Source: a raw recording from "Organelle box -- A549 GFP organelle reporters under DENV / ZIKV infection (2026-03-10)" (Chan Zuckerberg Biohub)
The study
Live A549 human lung adenocarcinoma cells, each well carrying one GFP-tagged organelle marker, were imaged in 3D every 6 h on a spinning-disk confocal in two uninfected wells, a Dengue-virus well and a Zika-virus well. The collection allows one marker to be compared across these conditions.

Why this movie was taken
It is one field of an uninfected control well (A3), one of 31 uninfected fields with this marker; it was not chosen for what it shows. Left: GFP-tagged ACTB, marking the actin cytoskeleton, as a maximum projection that may not span the cells' whole depth (gamma 0.7; brightest parts can saturate). Right: label-free phase, one plane, reconstructed from brightfield. There is no nuclear or infection channel. Scale 0.353 µm per pixel. Only 4 frames, at 0, 6, 12 and 18 h after the first; filming began a few hours after virus was added to the infected wells. Cells can move, divide or detach unseen between frames. Contrast is fixed; bleaching, drift and focus are uncorrected. Fields of one well may overlap and are not independent replicates.

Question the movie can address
Without virus, what do cell shape, cell number and arrangement, and the ACTB signal look like at each time point, and does anything change over 18 h?

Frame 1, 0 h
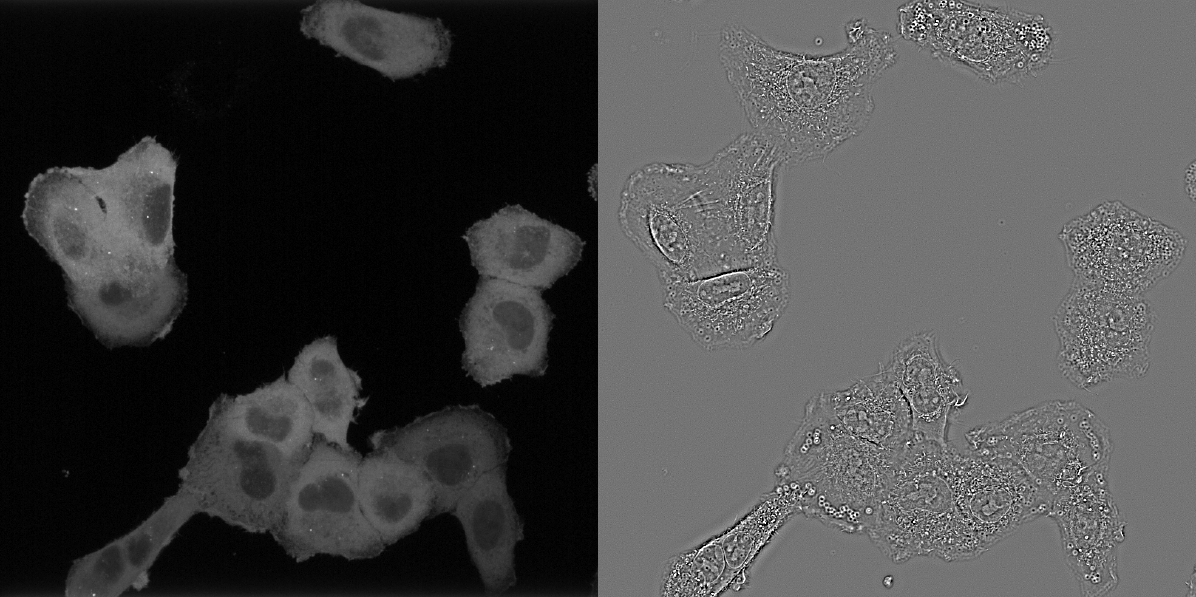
These A549 cells are epithelial-like lung carcinoma cells whose shape depends on a balance between actin monomers and filaments. At the margin, new filaments push the membrane outward. Along the cortex and at contacts, filaments under myosin tension hold cells in shape and together. GFP-ACTB reports both pools, so a smooth cytoplasmic glow probably includes much unpolymerised actin, and brightness alone does not measure filaments. This well received no virus, so it gives the baseline of spreading, movement and division against which infected cells can be judged.

At the start, roughly fifteen cells sit well spread at low density, in a trio, a pair, a larger island and a few looser cells, with much open substrate for migration. ACTB fills the cytoplasm and is weaker over the nuclei, while free edges carry brighter ruffle-like rims and short spikes, consistent with local actin assembly. Few stress fibres can be resolved, perhaps because the diffuse pool masks them. Scattered bright puncta could be small actin patches or tag aggregates. One broad, intact cell beside the trio shows in phase but almost lacks ACTB signal, so expression is uneven and GFP alone would undercount cells. Several nuclei are indented, and the elongated cell at the island's edge may hold two nuclei or be two cells. No cell is clearly rounded for mitosis.

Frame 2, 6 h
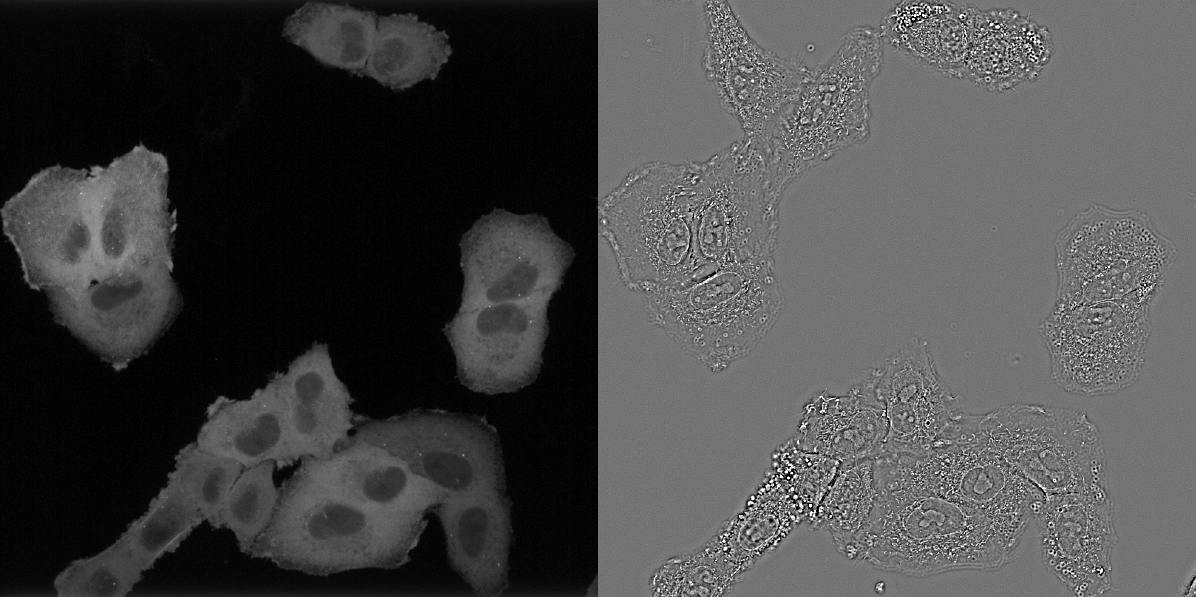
The population is growing while cells rearrange. Three sites now hold two cells where one stood: the lone cell at the top of the field, the nearly ACTB-negative cell beside the trio, and probably the island cell with the large, indented nucleus, replaced by two smaller cells with small nuclei. Division best explains these pairs, though six hours hid any rounding or cleavage and neighbours could have moved in. Both products of the ACTB-poor cell remain dim, as expected if low expression is inherited.

Nuclei have moved toward shared contacts: centre-to-centre distance fell from about 31 to 14 µm in the trio's upper cells, whose outer edge spread with actin-rich margins, and from about 27 to 14 µm in the right-hand pair. That pair has smoother outlines and has filled in the notch at its junction, but a seam still separates the cells. The island's central cells are broader with a less distinct contact, while a gap has opened beside the small cells. Adhesion and contractility are probably being rebalanced locally. The elongated cell's two nuclei have moved apart, favouring two cells, and a straight ACTB bundle along its side suggests tension. Refractile granules now crowd its flank and the nearest small cell. Overall ACTB brightness changed little.

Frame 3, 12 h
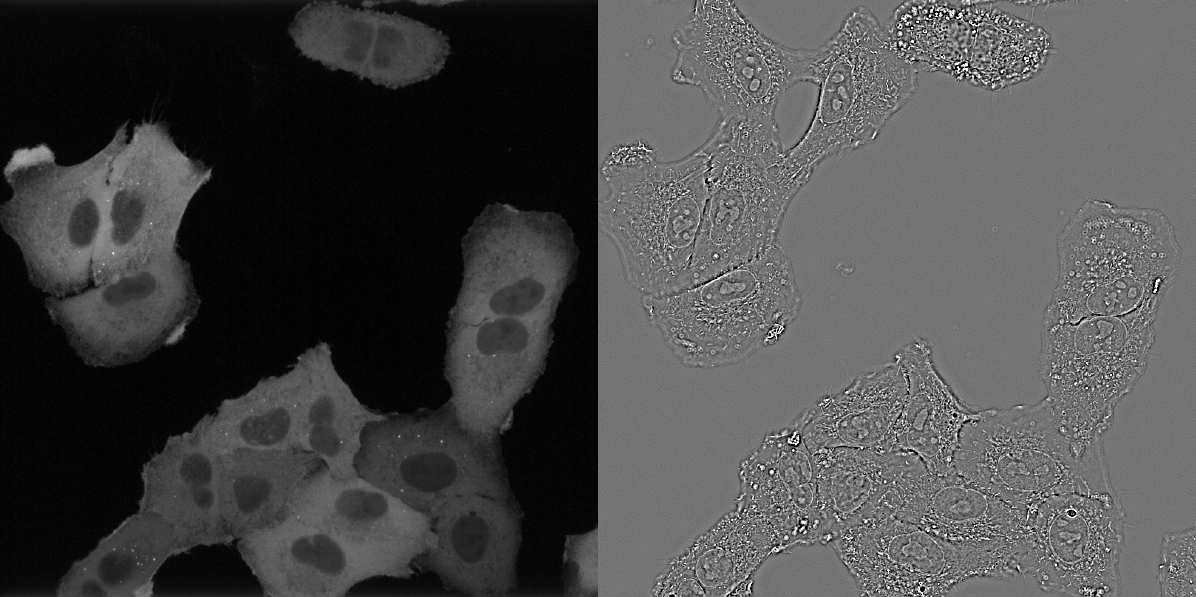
The cells have shifted from adding cells to spreading and joining, but the ACTB-poor sisters have begun to part. A lens-shaped space has opened between them, leaving a bridge on one side and contact with the trio's tip on the other; both stay dim and well spread. I see no new division site; the new cells come from the field's lower-right and top borders. The island's gap has closed as the two small cells flattened into it; their nuclei have about doubled in area, from roughly 55-75 to 130-145 µm², as expected of daughters growing after mitosis. The right-hand pair has lengthened until its lower cell touches the island, so two groups now meet, though a mature junction cannot be inferred.

In the trio, actin-rich protrusion is concentrated in a bright ruffle at one outer corner and a smaller one on the lower cell. Concave edges between corners suggest contractile tension between adhesions. Fine ACTB spikes at the tip extend into the area of an ACTB-poor neighbour, so they mark a contact and need not mean retraction. The lower cell's boundary is sharper, with narrow clefts. The top pair has a smooth shared outline, but an ACTB-rich seam and a phase boundary between its nuclei still show two cells. Puncta are more evident, perhaps partly from focus.

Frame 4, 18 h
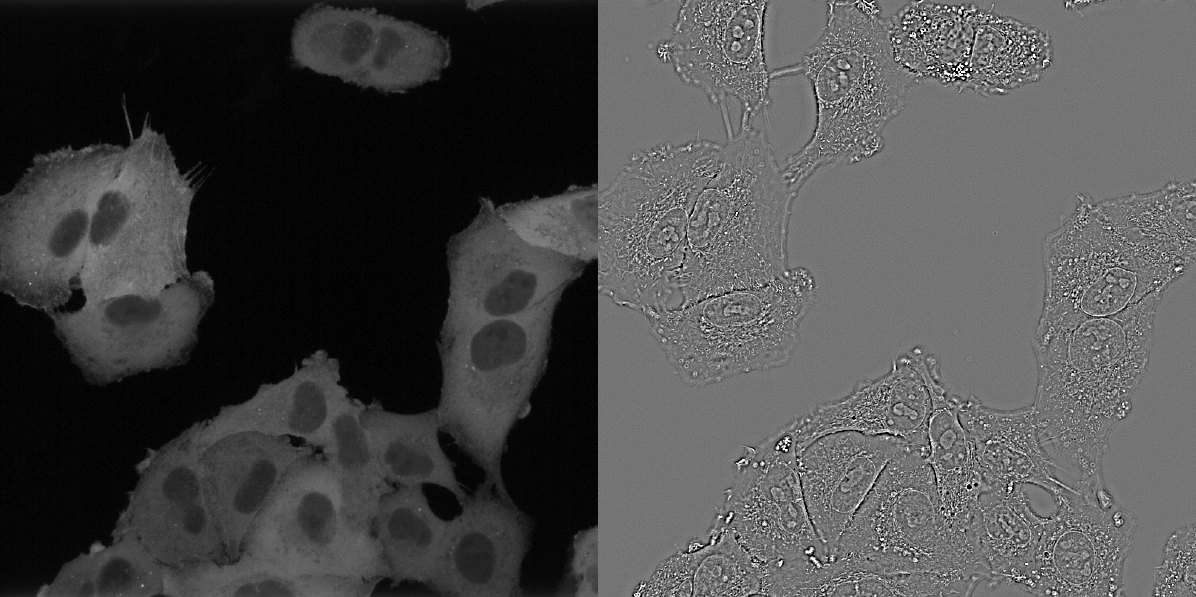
Growth and contact remodelling continue: cells pull apart in some places and join in others. The ACTB-poor sisters have drawn further apart, their bridge reduced to a straight strand about 10 µm long that, like them, carries no measurable ACTB signal. The trio's upper-right cell, now with fine bundles along its flank, reaches the sisters with its long ACTB spikes: one, about 14 µm long, spans open space to one sister, and a cluster meets the other's tail. They are therefore cell-to-cell links, probably drawn out as the cells separated. A549 cells can form tunnelling nanotubes (PMC10427768), but nothing here shows an open channel or transfer. The trio's bright ruffle has given way to a broad, serrated edge, so that protrusion was transient, while a strand-spanned gap has opened at the three-cell corner.

In the island, two smaller, similarly dim cells with smaller nuclei replace the dim, large-nucleus cell, probably another division. An oval gap has opened between them and the neighbouring cell, and a strand-crossed one separates them from the right-hand pair's tapered tail, as if contacts were lost when the dividing cell changed shape. A bright cell has entered from the border to touch the pair. Puncta are fewer, arguing against steady aggregate build-up. Mean ACTB brightness within cells is little changed, with no evident rounding or death.

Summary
These A549 cells keep their shape through actin assembly pushing the membrane outward at free edges, opposed by tension on adhesions and contacts. GFP-ACTB reports both monomers and filaments, so its cytoplasmic glow is not a filament measure. At 0 h about fifteen cells sat in small groups on open substrate, with ruffled rims. By 6 h three sites held two cells in place of one, best explained by unseen divisions, and nuclei in the trio and the right-hand pair had moved together. By 12 h the cells had mainly spread and joined: the small island cells flattened into the gap, the right-hand pair reached the island, and a bright ruffle marked one corner of the trio, but the ACTB-poor sisters had begun to part. By 18 h that ruffle was gone, the sisters were joined by one ACTB-poor strand and linked to the trio by ACTB-containing ones, and another probable division appeared in the island beside new gaps. Protrusion and contacts thus turned over within hours while the cells stayed spread.

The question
The movie answers this partly. In this uninfected field, all four frames show spread cells with modest, diffuse ACTB, weaker over nuclei and locally enriched at edges. Visible cell number rises from roughly fifteen to seventeen to just over twenty, through probable divisions (0 to 6 h and 12 to 18 h) and entry from the border (12 and 18 h). The area of ACTB-positive cells grows by about half, from roughly 12,400 to 18,600 µm², partly through spreading: the trio enlarges by about 60% without a visible division. Arrangement also changes: separate groups at 0 h are partly joined at 12 and 18 h, while some contacts open. Mean ACTB brightness within cells falls only about 8%, which thinning during spreading or bleaching could explain. Two other uninfected fields, one from each uninfected well, show similar area gains and 7% falls. No death is evident. Six-hour gaps hide individual events, and without infected cells this field cannot show a viral effect.

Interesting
1. Nuclei shift toward shared contacts. In the right-hand pair they lie fairly central at 0 h but beside the contact from 6 h, and the outer cytoplasm lengthens by 12 h; the trio's upper nuclei shift likewise. Contacts may polarise neighbours to protrude outward. The position is clear, the cause uncertain. Filming every few minutes with nuclear and centrosome markers, with and without E-cadherin blockade, would test it.

2. The nearly ACTB-negative cell and its two likely daughters all stay dim yet spread normally. Although ACTB-containing strands from the trio reach them at 18 h, no signal is seen filling them. Reporter silencing or an untagged subpopulation could explain their dimness; untagged actin would still support shape. Persistence is clear, lineage fairly secure. Phalloidin staining and genotyping of sorted dim cells would distinguish these.

3. The lone top cell is packed with refractile granules in phase, and its likely daughters keep them to 18 h, two to four times as densely as the rest of the field. The elongated cell and the small cell next to it match them at 6 h but lose most by 12 h. The granules may be lipid droplets or lamellar bodies, both found in A549 cells (PMC7846596), or stress vacuoles. Persistence is fairly clear, identity a guess. BODIPY and LysoTracker staining with lineage tracking would help.

